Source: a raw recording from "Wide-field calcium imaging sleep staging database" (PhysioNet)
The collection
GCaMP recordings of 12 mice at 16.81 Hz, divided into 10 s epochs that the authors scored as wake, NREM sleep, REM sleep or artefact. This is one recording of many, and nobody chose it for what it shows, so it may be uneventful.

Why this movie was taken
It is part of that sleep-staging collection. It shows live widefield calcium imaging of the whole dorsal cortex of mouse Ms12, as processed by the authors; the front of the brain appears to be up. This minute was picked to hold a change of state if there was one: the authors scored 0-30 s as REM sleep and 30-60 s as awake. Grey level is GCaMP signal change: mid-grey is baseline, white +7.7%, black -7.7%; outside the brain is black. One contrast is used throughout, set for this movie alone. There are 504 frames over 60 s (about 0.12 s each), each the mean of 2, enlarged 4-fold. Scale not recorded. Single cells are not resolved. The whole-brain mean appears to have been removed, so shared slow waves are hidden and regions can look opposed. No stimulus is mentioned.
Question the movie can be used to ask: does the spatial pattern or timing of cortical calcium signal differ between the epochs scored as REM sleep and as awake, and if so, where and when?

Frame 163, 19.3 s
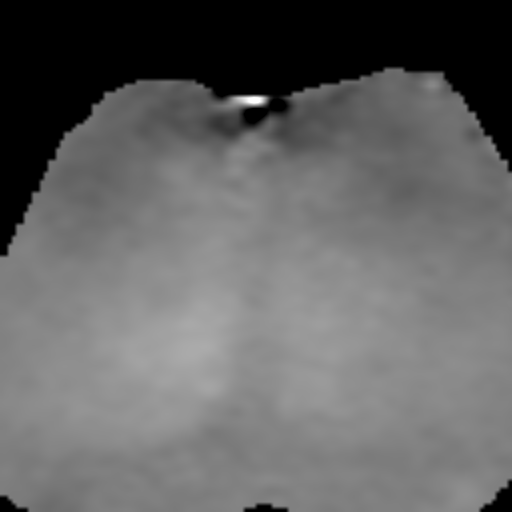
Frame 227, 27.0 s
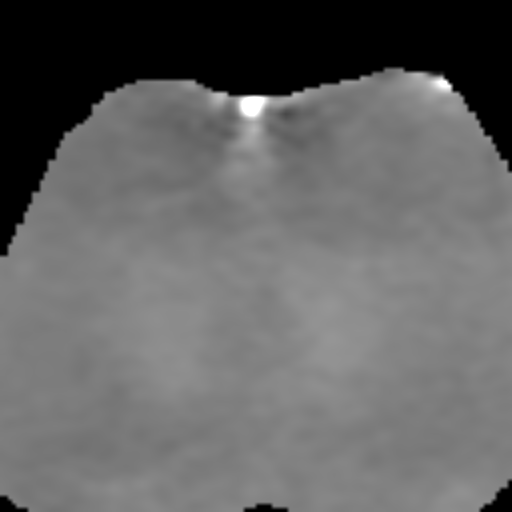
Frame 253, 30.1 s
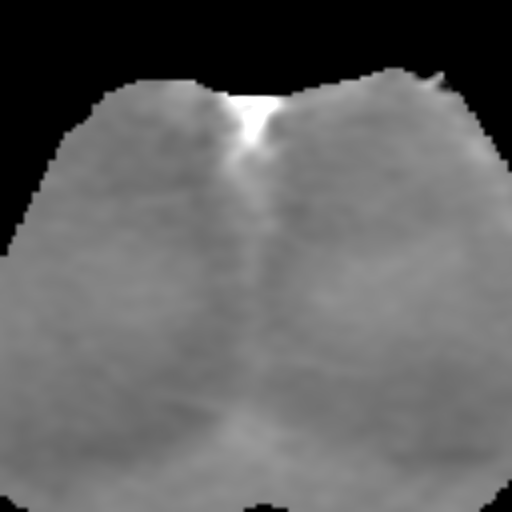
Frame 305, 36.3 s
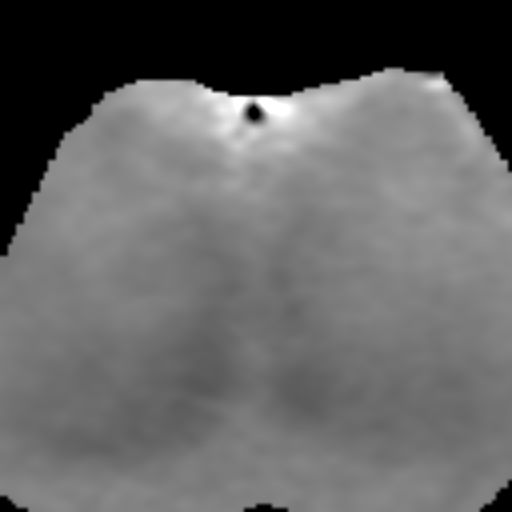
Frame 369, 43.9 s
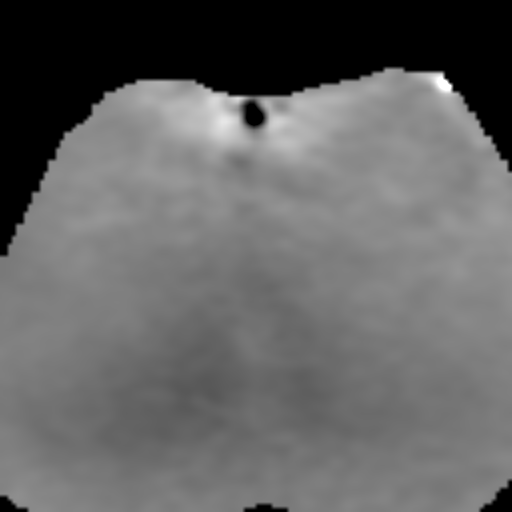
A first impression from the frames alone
Visual-side cortex seems to leave the REM pattern before retrosplenial and parietal cortex. Seen: at 27.0-27.3 s posterolateral cortex is at or below baseline while faint medial and central patches remain. At 30.1-30.8 s the lowest cortex is posterolateral, especially on the left. By 36-43 s the lowest part lies in medial parietal and retrosplenial cortex beside the midline, and by 56-58 s it is compact at the midline. The notes describe a two-step collapse but not this lateral-to-medial order. Inference: territories disengage in sequence, for example if thalamic or cholinergic drive to visual areas is withdrawn before the retrosplenial network lets go. A slow blood-volume change with its own spatial pattern could mimic this.

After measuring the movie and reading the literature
Visual cortex mostly falls with retrosplenial cortex
As one mouse goes from REM sleep to waking, visual and retrosplenial cortex fall in largely shared steps, and the "visual side first by seconds" order mostly arises because the visual side starts nearer baseline and changes less.

Tests that could not be run come first. There is no reflectance channel, global signal, EEG or muscle record, and no REM-to-wake movie from another mouse. Thalamic or cholinergic withdrawal is therefore untested, and everything below concerns two transitions in one mouse.

During REM posterior cortex is raised and frontal cortex lowered; after waking this reverses, as expected from mouse widefield work (PMC9653484). The first reader's sequence of maps is real. Lateral visual cortex passes half level before retrosplenial and medial parietal cortex in 4 of 4 hemisphere-transitions, by 2.4-2.5 s over retrosplenial cortex in the main movie and about 8 s in fc8.

Most of that order is not a delay. The collapse comes in two abrupt falls that visual and retrosplenial cortex largely share. In the main movie steepest descent is at 26.7-26.9 s and again at 29.9-30.2 s in all of these regions. Retrosplenial cortex starts higher and ends lower, so it needs the second fall to pass half way; lateral visual cortex needs only the first. A model giving every region the same times and different amplitudes reproduces main half times within 0.6 s; in fc8 it errs by up to 1.0 s for retrosplenial and 2.5 s for right parietal cortex. Its times were chosen after seeing the data, so it shows that unequal amplitude is sufficient, not that delay is absent.

Some evidence points the other way. At the first fall lateral visual cortex is steepest earlier in 4 of 4 hemisphere-transitions, by 0.11-0.47 s, whereas in earlier REM falls it led in only 3 of 26. Medial visual cortex shows no such lead, and the second fall is mixed, 2 of 4. A subsecond lateral-visual lead is possible; it is one or two distinct frames.

Processing could have produced part of the result. The brain mean was removed: adding back a shared 1-2% fall at 30 s nearly closes the main gap, a shared rise widens it, and fc8 needs the 2% fall. Frame averaging limits timing to about a quarter second. Vessel-like structure grows through both transitions, and blood volume reverses within seconds on waking from REM (PMC7758068).

The first fall resembles three of four REM fluctuations compared. Such collapses also occur earlier in REM, twice in main and three times in fc8, and never in the wake movie fc4 or the wake/NREM movie fc7. That it ends a REM event, with the second fall as awakening, is inference.

Medial parietal cortex falls about three seconds later in the main movie, only partly so in fc8. The record does not discuss any of this, and the dataset's paper was not found.

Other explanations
1. True earlier lateral-visual exit (about 15%, raised after). For: half-level order 4 of 4; step-1 steepest descent earlier 4 of 4 by 0.11-0.47 s, when within REM it usually follows. Against: about one or two frames rather than 2-8 s, medial visual shows none, step 2 mixed 2 of 4, RSC falls further at the same moment, one mouse.
2. Mean removal or choice of reference contributes materially (about 50%, can coexist). Adding a hypothetical shared -1%/-2% step at 30 s in main moves lateral visual to 29.3/28.7 and 29.5/29.3 s against RSC 29.4/29.8 and 29.5/29.8; +0.5% widens it (25.5/26.2 v 27.6/28.6). Against barrel cortex 26.1/26.5 v 27.6/28.3; against lateral motor 29.6/29.4 v 29.6/30.0. In fc8 the order survives -1% (29.6/30.5 v 34.0/34.3) and nearly closes at -2% (33.1/33.2 v 33.9/34.2). The true global signal is missing.
3. Blood volume or brain shift contributes materially (about 40%, can coexist). For: vessel-pattern correlation rises 0.60 to 0.92 in main (20-26.4 to 30.5-34 s) and 0.43 to 0.87 in fc8 (to 36-43 s), starting near step 1 (reference taken from those late windows); waking from REM reverses blood volume within seconds (PMC7758068). Against: broad areal maps like those seen during REM. Reflectance is needed and absent; haemodynamic correction is not recorded.

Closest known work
Nearest: PMC9653484 (opened in part), widefield calcium imaging in mice. Same: visual and retrosplenial cortex dominate REM, motor cortex dominates wake, the REM pattern is transient and often spreads from retrosplenial cortex; global signal regressed out. The last matches lateral visual usually following RSC in REM here. Differs: the passages read give no regional order at REM-to-wake (keyword check no match; figures and supplements not seen). Left as possibly new: only a subsecond lateral-visual lead or a later parietal fall, neither established.
PMC7758068 (opened in part): large blood-volume reversal within seconds at REM-to-wake, somatosensory windows; supports rival 3.
PMC12459234 (search abstract only): human EEG awakenings follow spatial gradients; different species and signal.
PMC5401891 (search abstract only): slow-wave motifs from anaesthesia towards awakening in mice; not REM.

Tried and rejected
A fixed delay of seconds between visual and RSC: rejected by step times and lags. My earlier reading that steps simply coincide: narrowed, because lateral visual is slightly early at step 1 in 4 of 4. Display saturation: under 0.3% of brain pixels at either limit in the main movie. Brightness drift: main frame mean about -0.08 to -0.15%. fc8 as duplicate footage: fine structure correlates 0.76 at equal times, but traces and second-step time differ (30 v 36 s), read as shared vessels (inference). Regions were hand-placed without an atlas. Untested because data are missing: reflectance, global signal, EEG/EMG alignment, other mice, thalamic or cholinergic drive. A check failed and was rerun as a check.

